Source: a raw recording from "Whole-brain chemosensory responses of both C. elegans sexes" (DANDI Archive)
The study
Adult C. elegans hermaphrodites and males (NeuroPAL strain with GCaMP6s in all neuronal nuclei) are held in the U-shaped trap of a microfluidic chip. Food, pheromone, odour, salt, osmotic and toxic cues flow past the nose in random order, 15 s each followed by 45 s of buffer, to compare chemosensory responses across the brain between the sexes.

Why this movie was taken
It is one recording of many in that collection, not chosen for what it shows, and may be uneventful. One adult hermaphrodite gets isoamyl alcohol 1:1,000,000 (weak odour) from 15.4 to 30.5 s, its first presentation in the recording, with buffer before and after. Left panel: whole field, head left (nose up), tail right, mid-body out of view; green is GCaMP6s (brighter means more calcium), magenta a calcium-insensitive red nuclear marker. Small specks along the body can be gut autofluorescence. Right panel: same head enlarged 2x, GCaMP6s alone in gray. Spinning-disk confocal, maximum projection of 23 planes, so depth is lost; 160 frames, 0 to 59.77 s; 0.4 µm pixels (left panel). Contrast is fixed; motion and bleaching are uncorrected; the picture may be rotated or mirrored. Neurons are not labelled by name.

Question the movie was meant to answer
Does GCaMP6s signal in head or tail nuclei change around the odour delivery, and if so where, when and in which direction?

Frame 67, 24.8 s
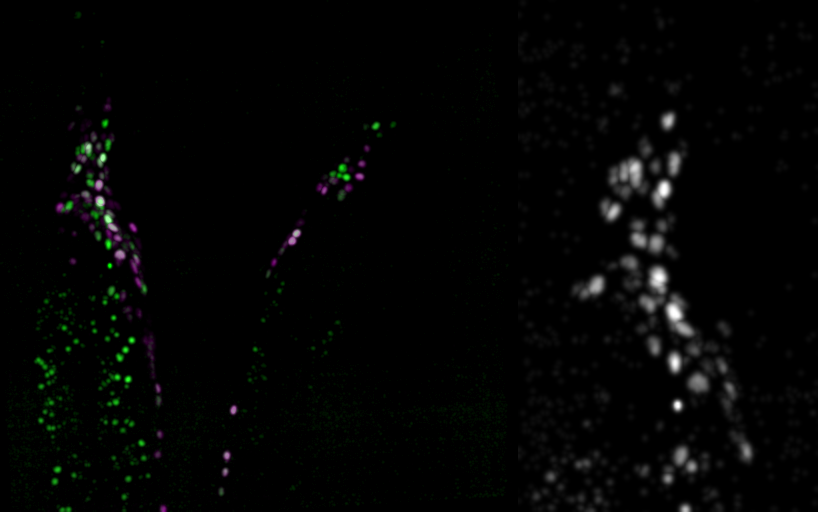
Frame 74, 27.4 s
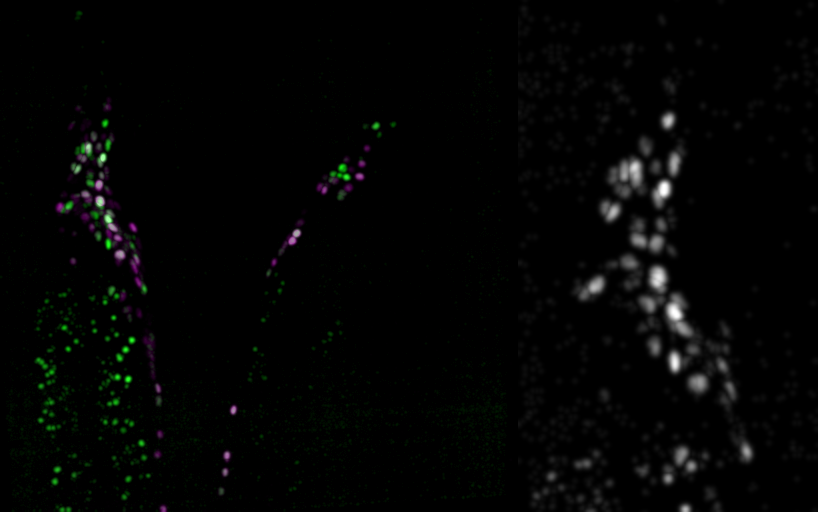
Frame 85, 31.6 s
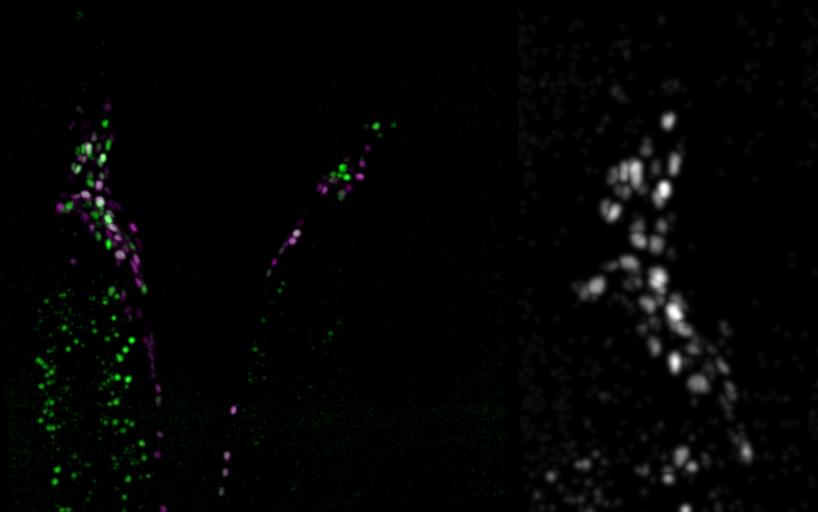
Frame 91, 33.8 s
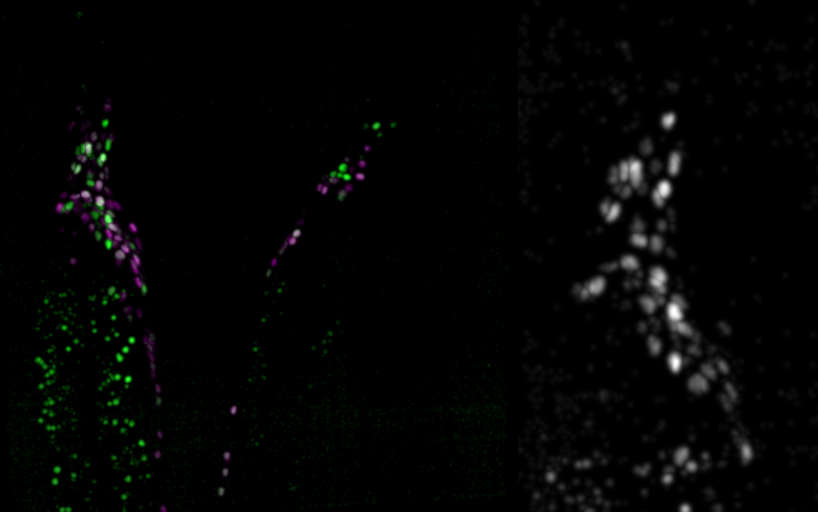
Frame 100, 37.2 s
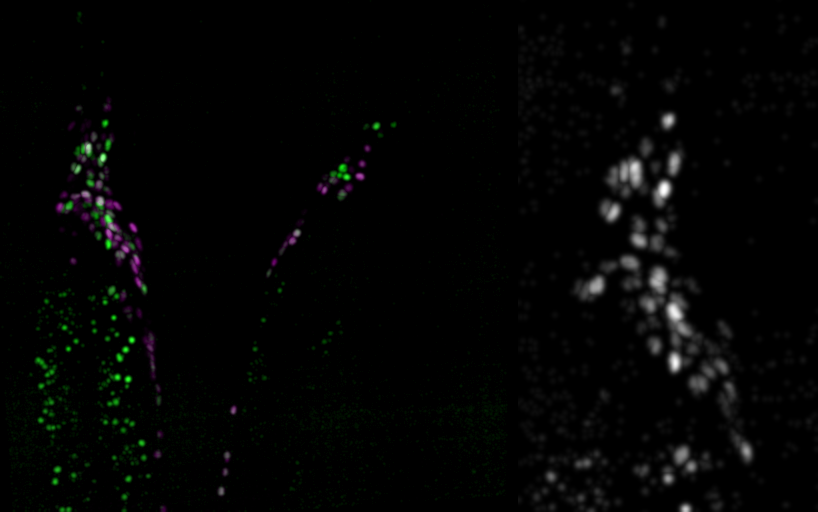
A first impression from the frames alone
A small trio rises late within one network state, at a similar delay after state entry in odour and in buffer. Seen in the frames: the ring-side nucleus and its companion begin rising at about 20 s, roughly 10 s after the network entered its state, and keep climbing until the switch back at 29-36 s. After the network re-enters that state at about 45-48 s, the companion rises from about 54 s and the ring-side nucleus from about 57 s, again some 8-10 s after entry but now in plain buffer. Inference: time since state entry predicts this rise better than time since odour onset, so its appearance 5 s into the odour is probably coincidence. The trio may build up towards state exit, like an adaptation or integrator signal, or simply be early members of the next state. Only one complete lead was recorded.

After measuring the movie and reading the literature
Some worm neurons ramp before the brain switches
In one trapped worm, three head neurons stayed low for about 12 seconds after the brain entered one of its two alternating activity states and then ramped up before it switched back, once during a weak odour and once in plain buffer; two repeats in one animal are too few to show an internal timer.

Tests that could not be run come first: aligning these cells to many state entries needs the full recording, and naming them needs the NeuroPAL colours. This clip holds two bouts in one worm, so a timer is not shown.

The worm's nervous system alternates between two opposed sets of active neurons, as immobilised worms are known to do. State A starts at about 7.7 and 44.6 s (medians of 11 nuclei). Three nuclei that the first reader picked out stay low early in A and ramp later: ring-side 20.2 and 56.6 s, neighbour 19.1 and 56.7 s, companion 20.0 and 55.9 s. That is 3 of 3 nuclei in 2 of 2 bouts. Screening all 51 active nuclei, 4 ramp in both bouts: the trio and one tail-side nucleus. The ramps are visible by eye.

Bout 2 is in plain buffer, 26 s after odour ended, so odour is not needed. The delay is about 12 s, not the reader's 8-10 s. The interval between the ring-side and companion ramps (35.8-36.4 s) is close to that between entries (36.8 s) and not that between exits (28.5 s). A fixed lead to exit is therefore unlikely: the lead was about 10 s, then 2.4-3 s, because a second switch begins in the last three frames.

Several results weaken the timing claim. Random onsets agree this well 11% of the time, and at half amplitude the two delays differ by 3 to 6 s. The companion makes a small earlier rise about 3 s into bout 2. The first switch falls at odour removal. In 5 other worms there is no clean repeat; the clearest slow risers there start at stimulus edges, including two at weak-odour onset, so an odour effect on ramp 1 remains possible.

The trio is not uniform. The ring-side nucleus and neighbour remain high in state B, while the companion peaks at the switch and decays. They look like early members of B and a transition cell, respectively; this is inference.

Could the processing produce this? Depth projection can merge cells: neighbour and ring-side correlate at 0.98 during ramps, so the neighbour may partly be overlap, although they part at 30-35 s. The companion is well separated. Drift is small. Clipping affects ring-side peaks (13% of frames), not onsets. Excerpting limits us to two bouts and cuts the second switch. The magenta marker, described as calcium-insensitive, carries the activity more strongly than green, by a channel swap or spectral mixing, untested; green alone confirms the rises in 6 of 6 cell-bouts but with looser timing.

The nearest paper opened, PMC6624016, already shows activity progressing within a state and predicting switches up to 30 s ahead. What is left is these unnamed cells' timing, with n=2. The source paper could not be read.

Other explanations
(a) Elapsed-time or integrator signal with fixed delay from entry: FOR, delays about 12.4 and 11.3-12.0 s; AGAINST, agreement within 1.1 s arises by chance 11% of the time under uniform onsets, the agreement weakens at 50% threshold, and the companion has an earlier small rise. About 0.12. 
(b) Fixed-lead predictor of exit: AGAINST, leads about 10 s and 2.4-3 s; the first exit coincides with odour removal. About 0.04. 
(c) Odour drives ramp 1: FOR, it starts 4.8 s into odour and reaches its top near odour offset, and nuclei 5 and 44 in rec_16066980 start slow rises at weak-odour onset; AGAINST, the same cells ramp in buffer in bout 2, and strong-odour responses begin at 15.0-16.5 s (valve 15.4 s), though that dose is 10,000-fold higher. About 0.15 that odour causes or shifts ramp 1. 
(d) Motion, focus, overlap or bleaching for the whole trio: AGAINST, small drift, opposed neighbours, separated nuclei (companion about 32 px from ring-side). About 0.02; for the neighbour alone, overlap is a real possibility. 
Remaining 0.02: other.

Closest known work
Nearest: PMC6624016 (Brennan and Proekt 2019; passages opened). In immobilised worms, position along a loop in phase space predicts motor command switches up to 30 s ahead, better than dwell-time statistics. Same: activity progresses within a state before the switch. Differs: 15 named neurons treated as a population, constant conditions. Left as new: only these particular unnamed nuclei with a similar delay in odour and buffer, n=2. 
PMC13661047 (eLife 2026; passages opened): NeuroPAL-GCaMP6s head imaging with bacterial stimuli; opposed AVA and RME clusters plus SMDD and SMDV with different dynamics. Same preparation type; passages read report no delay from state entry. 
PMC7014571 (Kaplan 2020; passages opened): fast oscillations nested in the slow forward/reverse command cycle, AIB driving the SMD switch. Same slow cycle; no late ramp in the passages. 
PMC8570696 (passages opened): RIM stabilises both states; AIB and RIB active in more than one phase. Cells active across a state boundary, no timing match. 
PMC13246447 (passages opened): SAAV ramps during reversals ahead of turns. Ramp within a state, but moving worms.

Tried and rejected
Head-panel green alone for onsets: increase real, timing too noisy. Magenta as a calcium-insensitive motion control: rejected, it follows the activity. My first report counted 2 of 5 other worms as showing the same kind of event; withdrawn, since the clearest of those rises start at stimulus edges. Automatic rise list misses the last-second rises in the main movie. The ramp-test cut-offs in a check were chosen after seeing the traces, and were looser for the shorter bout 2. Matching the trio across worms and naming cells: not possible from these projections. A further search was refused, quota used.

